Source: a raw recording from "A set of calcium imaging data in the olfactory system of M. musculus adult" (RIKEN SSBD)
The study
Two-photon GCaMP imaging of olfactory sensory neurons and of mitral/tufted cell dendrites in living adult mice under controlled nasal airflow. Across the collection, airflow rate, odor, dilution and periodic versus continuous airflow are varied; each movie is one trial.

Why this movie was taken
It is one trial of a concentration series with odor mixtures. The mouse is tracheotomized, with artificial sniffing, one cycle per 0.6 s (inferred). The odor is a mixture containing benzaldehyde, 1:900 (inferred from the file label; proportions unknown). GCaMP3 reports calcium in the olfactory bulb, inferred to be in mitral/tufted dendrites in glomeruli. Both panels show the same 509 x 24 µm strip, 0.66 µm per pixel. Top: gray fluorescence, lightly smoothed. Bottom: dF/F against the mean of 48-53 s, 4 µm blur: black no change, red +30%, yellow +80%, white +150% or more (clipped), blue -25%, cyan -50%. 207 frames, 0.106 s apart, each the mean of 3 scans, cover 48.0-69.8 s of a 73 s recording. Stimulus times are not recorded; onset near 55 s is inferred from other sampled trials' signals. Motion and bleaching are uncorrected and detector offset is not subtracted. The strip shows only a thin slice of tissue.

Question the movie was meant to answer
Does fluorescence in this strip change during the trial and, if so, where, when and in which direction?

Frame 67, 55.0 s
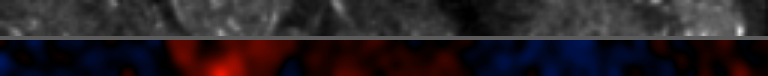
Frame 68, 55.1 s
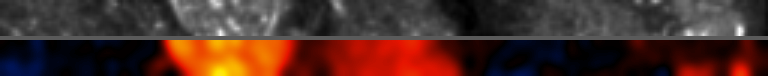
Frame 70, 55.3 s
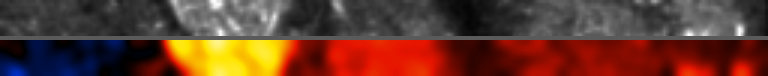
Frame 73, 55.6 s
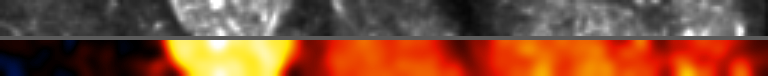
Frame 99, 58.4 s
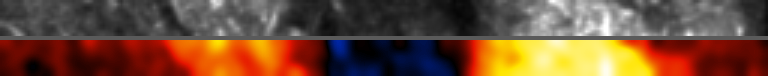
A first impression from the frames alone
Near-end neuropil appears to reverse or delay its sniff phase while the odor is on, then returns to step. Frames: before odor, near-end neuropil rises and falls with its neighbours (all up at 49.8 s, all down at 50.8 s). At 55.3-55.4 s it dips as the two tufts rise. At 58.4 s it is slightly raised while both tufts are in a trough; at 58.6 s it is lower while they have recovered. From 61.0 to 61.1 s it rises as the second tuft falls. After odor it is again low with them (65.0, 66.2 s) and high with them (64.7, 67.2 s). The notes recorded only a skipped first pulse. Knowledge: inhibition can shift the sniff phase of bulb output neurons. Inference: each odor sniff may evoke lateral inhibition in this region, cancelling the normal peak and leaving a later rise, so the odor would be coded here by timing with almost no change in mean calcium. The changes are only a few percent and come from sampled frames.

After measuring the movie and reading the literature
Odor slightly delays one bulb region's sniff rhythm
In three odor trials of one mouse, the left-end region kept pulsing with every artificial sniff but about 0.03-0.06 s later than before odor, while its bright neighbours pulsed about 0.1 s earlier, so they looked opposed although the left end itself never reversed.

Two tests that the proposed mechanism needs, a blank-air trial and a GABA-receptor block, could not be run, so cause stays open. And the headline claim failed: the left end reverses in 0 of 27 odor cycles.

Each artificial sniff makes the whole strip pulse, even without odor. The first reader saw the left end move against its neighbours in selected frames during odor, and proposed that lateral inhibition reverses or delays its phase with almost no change in mean calcium. The sampled frames are correct. At full rate, before odor, the left end peaks with the second tuft to within 10 ms. During odor its own rhythm is delayed by 51 ms, half a frame, while the two tufts advance by about 95-118 ms. The visible opposition is therefore mostly the tufts arriving early; picking still frames turned a quarter to a third of a cycle into an apparent reversal. The mean rises about 17%. Afterwards the left end returns to its phase but the tufts stay advanced.

The small delay is real in the data. All 27 odor cycles in three trials are late against the pre-odor phase, 24 of 27 later than every pre-odor cycle, and odor-free windows of the same length stay at or near zero or go slightly early (-19 to +4 ms). It survives registration, gamma, fit order and subtraction of light from the first or third tuft. The other four regions all advance. Averaging three scans blurs every region equally and cannot produce opposite shifts. Against this: the last cycle is nearly unshifted in two trials, the size depends on the assumed sniff period (39-63 ms in the main movie), and in the third trial the phase overshoots after odor.

The cause is inferred. The first pulse is lost in 3 of 3 trials, in proportion to local sniff amplitude, which favours early inhibition or reduced receptor drive. The raised mean and unchanged amplitude favour late excitation. Adding a late part and removing an early part give the same shift. An out-of-focus late glomerulus is also possible.

Odor-dependent sniff phase is known. In the nearest paper opened, putative mitral cells advance with stronger drive and putative tufted cells are hyperpolarized early (PMC7378796). Early glomeruli suppress output cells of later ones (PMC12236928). What is left is a delay in one weakly driven region, in one mouse. Iwata et al. 2017, the likely source, could not be opened and may already plot it. I score this as a modest case of a known kind.

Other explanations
1. Light from other tissue. T1 leak would advance near; subtracting 5-15% of T1 lengthens the delay in 3 of 3 trials (49-125 ms), and subtracting T3 leaves 37-70 ms. In-strip leak is not the source of the delay but could supply some of the mean rise (10% T1 subtraction cuts +17% to +4%). An out-of-focus late glomerulus above or below is not excluded: 0.25.
2. Late weak odor excitation on an unchanged airflow rhythm, no inhibition. Fits the raised mean; does not explain the lost first pulse: 0.35.
3. Reduced receptor-neuron drive (suppression or antagonism at the receptor). Not testable here: 0.2.
4. True reversal. Excluded: 0 of 27 cycles.
5. Motion. Registered delays 50, 60, 36 ms: <0.03.
6. Electronic undershoot from bright T1. The dip scales with local signal; dark gap and T4 do not dip (3 of 3). T3 dips in 1 of 3 (_41), which an undershoot could share, though T3 is itself a late responder: <0.05.
7. Pump timing change. Near and the tufts move in opposite directions at once (3 of 3). The best odor-epoch period is slightly shorter (594.5-596 against about 598.5 ms), i.e. phase drifts within the odor epoch: <0.03.
8. Projection, averaging or excerpting. Averaging 3 scans gives 5.7 frames per sniff: it blurs but applies equally to all regions and epochs, and cannot delay one region while advancing others. Gamma does not matter (raw gray 50, 62, 34 ms). Excerpting still frames did exaggerate the effect into a reversal. The thin strip leaves out-of-plane sources open.

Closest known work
Nearest opened: PMC7378796. Odor advances putative mitral cells' spikes (268.6 to 206.7 ms) in a graded way; putative tufted cells keep their timing and show early hyperpolarization. Same: odor shifts sniff phase, stronger drive means earlier. Differs: single cells; the passages read report no odor-evoked delay. What is left as new: a 34-62 ms delay in a weakly driven region beside advancing ones, in one mouse.
PMC12236928 (opened; preprint): mitral/tufted cells of later-activated glomeruli are mostly inhibited early, benzaldehyde included. Differs: somata and optogenetic probing, not a steady phase delay.
PMC6597857 (opened): artificial-inhalation imaging; delayed, varied latencies; phasic suppression sparse (9% of mitral, 2% of superficial tufted responses). Differs: averages to single inhalations.
PMC4801895 (opened): surround inhibition at 200-500 um within 15-40 ms. Differs: light stimulation, no odor.
Iwata et al. 2017 (not available): probably closer than all of these; not read.

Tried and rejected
Tried: epoch, three-cycle and single-cycle fits; no-odor null windows; cross-correlation; residual bootstrap; polynomial order and period sensitivity; registration; T1/T3 leak subtraction; column and block maps; dark-gap check; phasor difference; trough comparison. Rejected: reversal, 'no mean change', in-strip scatter as the source of the delay, motion, pump drift, additive electronic dip.
Measurements against my reading: last odor cycle only +4 and +6 ms in main and _41; delay moves about 12 ms per 1 ms of assumed period; odor-epoch period slightly short; _41 post-odor phase is -17 to -19 ms, not zero; T2 fit in _41 is weak (R2 0.56); dip scaling weaker in _38; T3 also dips in _41; raised mean argues against sustained inhibition.
Limits: black level and offset unknown, so percentages are approximate; region chosen by the first reader; one mouse, one field, no blank trial, no pharmacology.

